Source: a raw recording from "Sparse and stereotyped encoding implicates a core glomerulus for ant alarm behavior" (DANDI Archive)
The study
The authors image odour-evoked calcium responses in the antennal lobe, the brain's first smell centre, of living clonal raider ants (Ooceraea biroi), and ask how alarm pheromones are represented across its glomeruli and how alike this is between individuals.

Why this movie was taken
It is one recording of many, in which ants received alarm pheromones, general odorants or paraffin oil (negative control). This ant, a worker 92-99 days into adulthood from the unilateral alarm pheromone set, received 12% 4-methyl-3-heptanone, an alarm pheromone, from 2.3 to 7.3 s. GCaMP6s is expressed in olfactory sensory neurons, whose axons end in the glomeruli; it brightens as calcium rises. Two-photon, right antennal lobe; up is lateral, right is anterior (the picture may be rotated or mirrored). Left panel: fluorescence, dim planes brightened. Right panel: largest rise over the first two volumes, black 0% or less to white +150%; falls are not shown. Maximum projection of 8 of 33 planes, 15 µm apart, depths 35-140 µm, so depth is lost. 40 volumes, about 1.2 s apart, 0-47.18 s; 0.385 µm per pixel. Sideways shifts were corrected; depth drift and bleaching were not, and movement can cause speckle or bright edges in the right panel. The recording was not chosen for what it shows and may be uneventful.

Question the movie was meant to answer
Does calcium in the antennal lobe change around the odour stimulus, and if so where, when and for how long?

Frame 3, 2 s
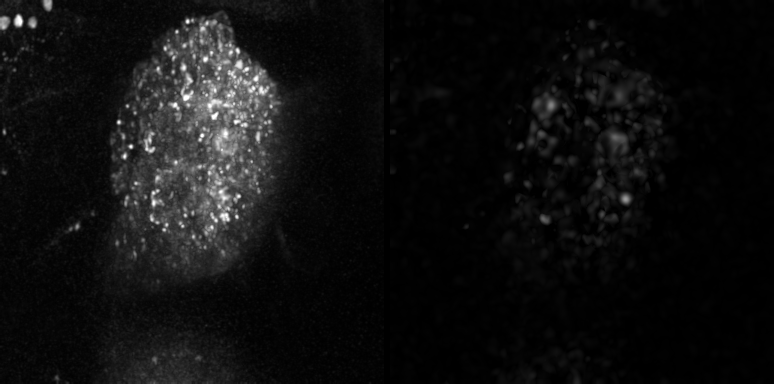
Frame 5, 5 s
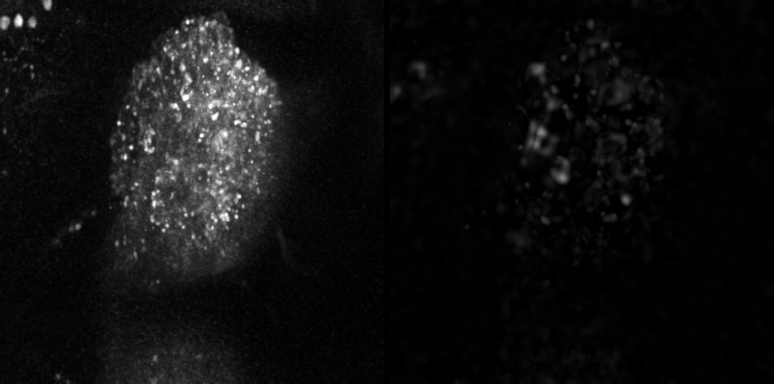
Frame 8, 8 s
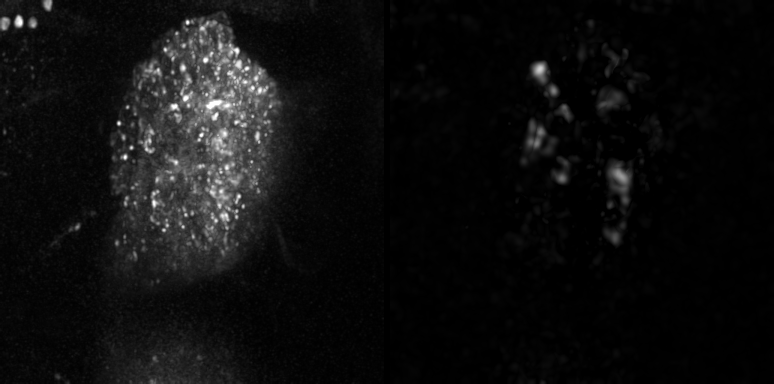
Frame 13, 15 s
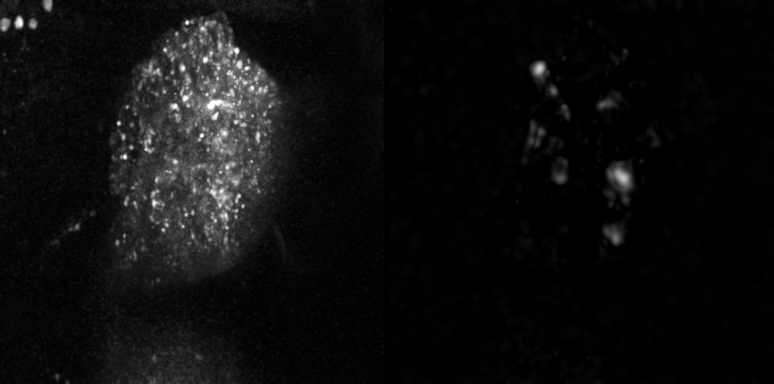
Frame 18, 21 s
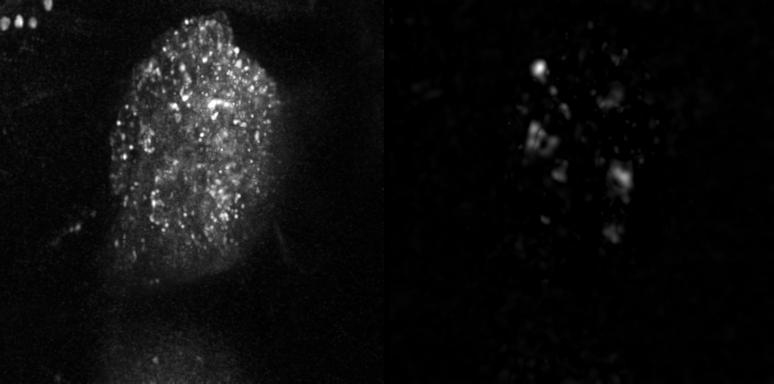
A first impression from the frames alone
The 39-41 s flare falls at nearly the same place as the lateral patch seen during and after the odour: one site that may switch on repeatedly. Seen: the notes treat the dim lateral patch (7-18 s) and the anterolateral flare (39-41 s) as separate, but in the close-ups they overlap almost fully in projection. The same place is also faintly raised at 2 and 5 s, swells at 17-18 s and carries an arc at 34 s. Inference: one glomerulus, or a few stacked ones, may be weakly recruited by the odour and then fire again in bursts lasting seconds. Rival: the bright curved structure there makes this place unusually sensitive to depth shift, and the 17-18 and 34 s events coincided with such shifts. The rounded 39-40 s shape, which appears while nearby speckle is not increasing, fits that rival least well.

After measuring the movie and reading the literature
Neighbouring spots, not one, flash after alarm odour
In an ant smelling an alarm pheromone, the bright patch seen about 30 seconds after the odour lies about 6 micrometres from the patch lit during the odour, so they are not the same spot; the first spot brightened again at about 34-37 s, but tissue drift could explain part of that.

What could not be tested comes first. Neither the 33-plane stack nor an odour-free recording was available, so depth movement, and whether the odour causes the late events, stay open. A test with windows not chosen by eye also came out partly against re-firing: in this movie 4-12% of lobe sites show a late rise as large as the one at the curved site.

The question was whether a patch lit during the alarm odour and a flare at 39-41 s are one site firing repeatedly. In the one movie showing both, they are not the same place. The odour patch sits on a bright curved structure (A); the late flare (C) lies 6.6 um lateral to it, with almost no overlap of outlines and no map correlation. Factorisation gives A, lit at 6-23 s and again at 34-39 s; B, beside it, raised at odour onset and at 17-19 s; and C, at 39-42 s. The reader's list of swells at 2, 5, 17-18, 34 and 39-41 s strings these together. The 2-5 s rise is no larger than onset motion gives elsewhere.

Part of the idea survives: A itself comes on again with its own outline (IoU 0.68, r 0.92). A fixed bright structure returning to a sampled plane would do the same, and local texture is furthest from its early state at that moment. C is the firmer event, matched by 1-3% of sites in the unchosen scan.

The same ant's second trial with this odour also shows A brightening late, jumping within single volumes at 18 and 23 s without a texture jump, and only 1-2% of sites do as much. But A was not clearly lit by the odour in that trial, and the drift-corrected timing depends on the model. C did not recur (0 of 2), and A was silent with 6-methyl-5-hepten-2-one (0 of 1, poor registration). Late flares somewhere in the lobe occur in all six movies, many from motion.

The projection of 8 planes 15 um apart could itself bring together sites at different depths, or let drift swap planes, so it can produce apparent overlap and some of the late rises. The dF/F panel takes the largest plane, which favours edges; the raw panel agrees for C and A.

I favour neighbouring sites with separate time courses; re-firing of A is an even bet. Fly receptor-neuron axons are known to show off and prolonged calcium responses. What would be new is a discrete second event at one site, so far in two trials of one ant. The source paper could not be read.

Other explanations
(1) One site switching on repeatedly, including at 39-41 s (first reader): against, IoU 0.03 and the 6.6 um displacement; for, B lies between A and C, is partly raised in both periods, and B-C traces correlate 0.59, though their measuring windows overlap. About 0.1. (2) Depth drift moving a bright structure into a sampled plane: for, a fixed structure would give the same outline each time, local texture is furthest from the early state when A re-rises, and the unchosen-window test leaves A borderline; against, no abrupt texture change, in-plane shift at most 0.6 px, raw left-panel brightness also rises, fast jumps in trial 2. About 0.4 for A, 0.25 for C. (3) One large glomerulus with subregions active at different times or depths: footprints are 18-26 um2 at half maximum, which is small for a glomerulus (inference); not excluded. About 0.2. (4) In-plane misregistration: rejected by the 0.6 px limit.

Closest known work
Nearest, PMC5960692 (opened, passages only): Drosophila receptor-neuron axons show on, off and prolonged calcium responses, and post-odour patterns unlike odour patterns. Same: late activity in sensory axons after odour. Differs: species, and no discrete repeat event at one site in the passages read. Left as new, if real: a discrete second brightening at the same site 11-30 s after odour end, in one ant. PMC11265976 (opened, read in part): same line, sensor and odours; sparse responses and one slow decay to 3-hexanone in old ants; no late re-activation in the passages read. PMC13733831 (opened, abstract only): spontaneous calcium events in pupal ant sensory neurons; differs in stage and no odour. PMC10299490 (not opened, search abstract only): honeybee glomerular links without stimulation.

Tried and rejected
Unrestricted-box centroids were captured by the spot at (204,101) in frames 29-36; boxes excluding it were used. First NMF run failed on a library argument. Left-panel difference images were dominated by puncta motion. The 2-5 s swelling was rejected as indistinguishable from onset motion. The initial z scores used windows chosen by eye; the unchosen-window scan lowered confidence in A and B. Site matching across ants was not attempted. Positive control: the visible odour-lit glomerulus at (236,178) stands out in both same-odour trials (0.1-0.8% of sites as large, frames 6-22) and not with the other odour.

